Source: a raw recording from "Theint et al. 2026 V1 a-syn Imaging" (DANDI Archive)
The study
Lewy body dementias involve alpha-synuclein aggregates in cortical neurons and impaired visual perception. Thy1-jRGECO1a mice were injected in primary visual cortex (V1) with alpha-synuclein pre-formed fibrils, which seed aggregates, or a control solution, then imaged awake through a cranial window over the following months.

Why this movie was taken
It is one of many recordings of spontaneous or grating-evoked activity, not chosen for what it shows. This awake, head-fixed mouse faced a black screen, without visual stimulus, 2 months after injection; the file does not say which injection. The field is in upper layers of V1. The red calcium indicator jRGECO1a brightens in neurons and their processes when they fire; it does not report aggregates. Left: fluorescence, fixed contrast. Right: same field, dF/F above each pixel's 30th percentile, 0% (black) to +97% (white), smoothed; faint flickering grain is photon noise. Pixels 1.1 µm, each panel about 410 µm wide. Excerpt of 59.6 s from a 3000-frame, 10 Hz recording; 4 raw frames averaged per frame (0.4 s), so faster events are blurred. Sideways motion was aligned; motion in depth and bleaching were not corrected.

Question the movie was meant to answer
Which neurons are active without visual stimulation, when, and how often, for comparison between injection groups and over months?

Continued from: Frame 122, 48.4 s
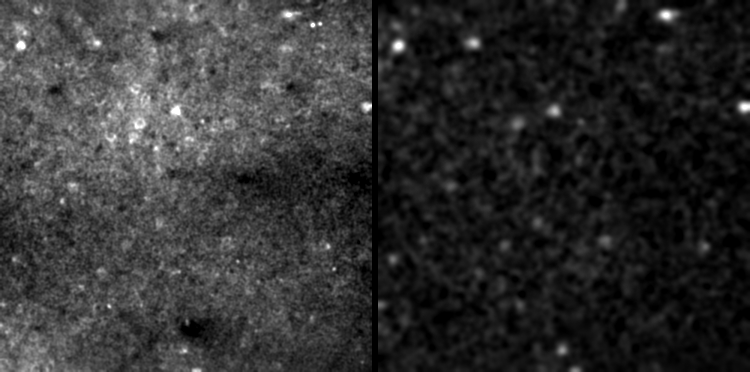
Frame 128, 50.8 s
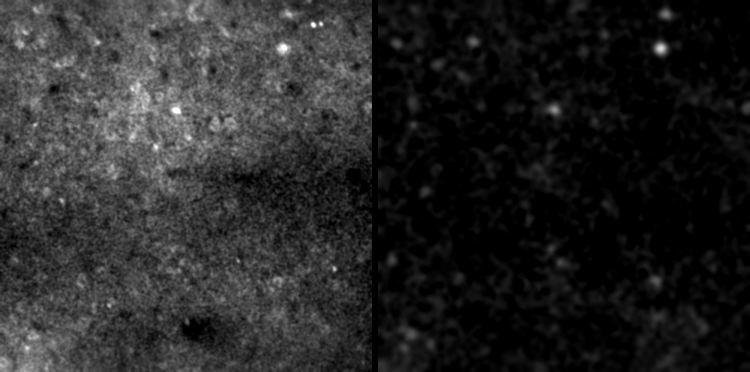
Firing keeps passing between small groups, while the two most persistent sources finally wind down. The right-edge cell dips at 48.8 s, is at the top of the scale at 49.6 and 50.0 s and fades to near baseline by now. The top-edge source stays high until about 50.0 s and then tapers. The focal plane has moved between 50.0 and 50.4 s but is back at 50.8 s, when both cells are still fading, so a real end to their bursts fits better than loss of focus alone.

About five lower-right sources in a rough line brighten together at 48.8 s, and most are gone by 49.2 s. Shared local input could recruit them, but new somata become visible at the same moment and an upper-left neuron vanishes, so depth motion probably contributes. The lowest is still clear at 49.2 s, fades, reappears at 50.0-50.4 s and is weak again, perhaps firing intermittently.

The lower partner of the ring pair is modestly raised at 49.2 and 49.6 s and at baseline by 50.0 s with its ring still visible, favouring a brief burst. An upper-right neuron is bright at 48.8 s, absent until 50.4 s and bright now. Nearby rings had already returned at 50.4 s, so new spiking is plausible, though not certain.

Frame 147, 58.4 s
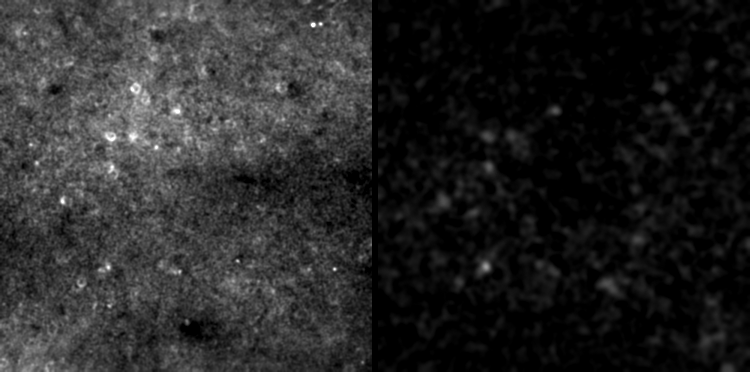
Firing rotates through scattered neurons, falls silent at 56.0 s and recovers only in a few cells, so activity ends this interval sparse. An upper-right neuron gives a strong burst at 52.0 s, fades, rises modestly again at 53.2 s and is near baseline by 54.4 s with a faint ring remaining, so it probably fired twice.

At 54.4 s about ten neurons across the field are modestly raised while neuropil lifts to about 5% above baseline. The resting rings are at their steadiest here, so weak shared drive is more likely than focus to link them. One of these, near the middle, falls to baseline by 56.0 s with its ring still clear, favouring waning spiking. A top-edge neuron then flashes to the top of the dF/F scale at 55.2 s. An upper-field neuron raised at 54.4 and 55.2 s drops out for the quiet gap, jumps up at 56.4 s, peaks at 56.8 s and fades by 58.0 s. Rings stay steady across the gap, so a separate, longer burst is likely.

Now several rings left of centre stand out with only weak dF/F, and a lower-left neuron gives the clearest signal. Across this excerpt, cells mostly fire in small, changing sets; that alone cannot identify the injection.

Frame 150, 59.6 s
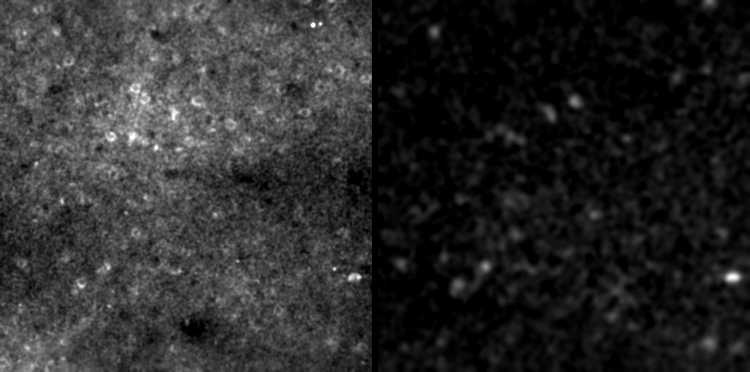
Firing recovers slowly from the quiet spell but stays sparse, passing again between small sets of neurons. The lower-left neuron is brightest at 58.8 s, weaker at 59.2 s and raised again now, probably through intermittent spiking. At 59.2 s the brighter source lies about 9 µm away, at the position of the neuron that fired from 32.0 to 33.2 s, so this is a brief burst in a neighbour rather than movement of the cell. A third ring just below and to the left rises at 59.2 s and stays up. It was visible near baseline at 58.4 s, which favours spiking. Three adjacent cells active within a second may share local input.

A lower-field neuron left of centre flashes at 59.2 s and is weak now with a clear ring remaining, fitting a brief burst, while an upper-field neuron climbs over the last two frames. The strongest rise comes last: a right-edge source, possibly two touching somata, goes from baseline to very bright within 0.4 s. Its decay falls outside the excerpt.

The resting rings change little over these last frames, so most of these events probably reflect calcium rather than focus, though a small depth shift cannot be excluded for single cells.

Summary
In this slice of V1, mainly excitatory pyramidal neurons exchange recurrent input. Spikes admit calcium and jRGECO1a brightens; in Thy1 lines it halves within about 0.1-0.2 s (PMC6181368), so signals lasting a second mean continued spiking. With only a black screen in view, small, changing sets of neurons fired throughout: about seven clearly raised somata per frame, none at 30.4 and 56.0 s and at most about nineteen, at 46.8 s. No population-wide burst appeared.

Some cells gave compact bursts, such as one near the ring pair at 13.6 s. Others held calcium up for about a second, such as the upper-right double source from 27.6 s, a lower-left neuron at 32.0-33.2 s and one left of centre at 33.6-34.4 s. Joint rises came at 23.6, 27.2, 37.6 and 46.8 s; that at 46.8 s had narrowed by 47.2 s. The focal plane also wandered slowly, so different cells were in view at different times.

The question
Partly. The movie shows which visible neurons probably fired and roughly when. Events are most convincing where a resting ring stayed visible before or after the flash, as at 33.6-34.4 and 36.0-37.6 s, or where the whole resting pattern held, as at 23.6 and 37.6 s. "How often" is answered loosely: two upper-right neurons rose above about 40% dF/F eleven to fourteen times in the minute, a neuron left of centre about seven times and most others only once or a few times. The top-edge and right-edge sources cannot be counted this way, because they were visible in one depth range only. Averaging to 0.4 s and uncorrected depth motion prevent reliable rates. One minute from one animal of unknown injection cannot compare groups or months.

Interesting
1. The top-edge, right-edge, an upper-left and a bottom-edge source look unusually active, but they come and go together with the resting pattern of the rest of the field. Judged by that pattern, the top-edge and right-edge sources were never raised in the opposite plane. Focus therefore explains much of their recurrence. They also change within their plane, as when the right-edge cell fires at 14.8 s and both fade by 51.2 s, so they do spike. I am fairly sure of both points. Movement might shift the brain and excite these cells at once; running records and a calcium-insensitive reference would separate the two.

2. The neighbouring ring pair fired in sequence at 6.0-8.0 s, the upper partner first and the lower one longer. At 17.2, 46.8 and 49.2-49.6 s only the lower partner was raised. Lying side by side therefore does not make them fire as a unit. Confidence is moderate, with one overlap in a minute. Neuropil-corrected correlations against shuffled data, then paired recording, could test shared input.

3. Neuropil swung between about 10% below and 11% above baseline, with rises at 14.8, 27.2, 37.6, 46.8 and 48.4 s. These followed the number of raised somata (correlation about 0.5) but hardly the focal plane (about 0.1), and three other spontaneous recordings, two from this mouse, show similar coupling with somata. Shared input or arousal is thus likelier than focus, and at 14.8 and 48.4 s it drove few additional somata. V1 neuropil is known to be more coherent than cell firing (PMC5519560). Confidence is moderate; pupil and running measurements would test it.

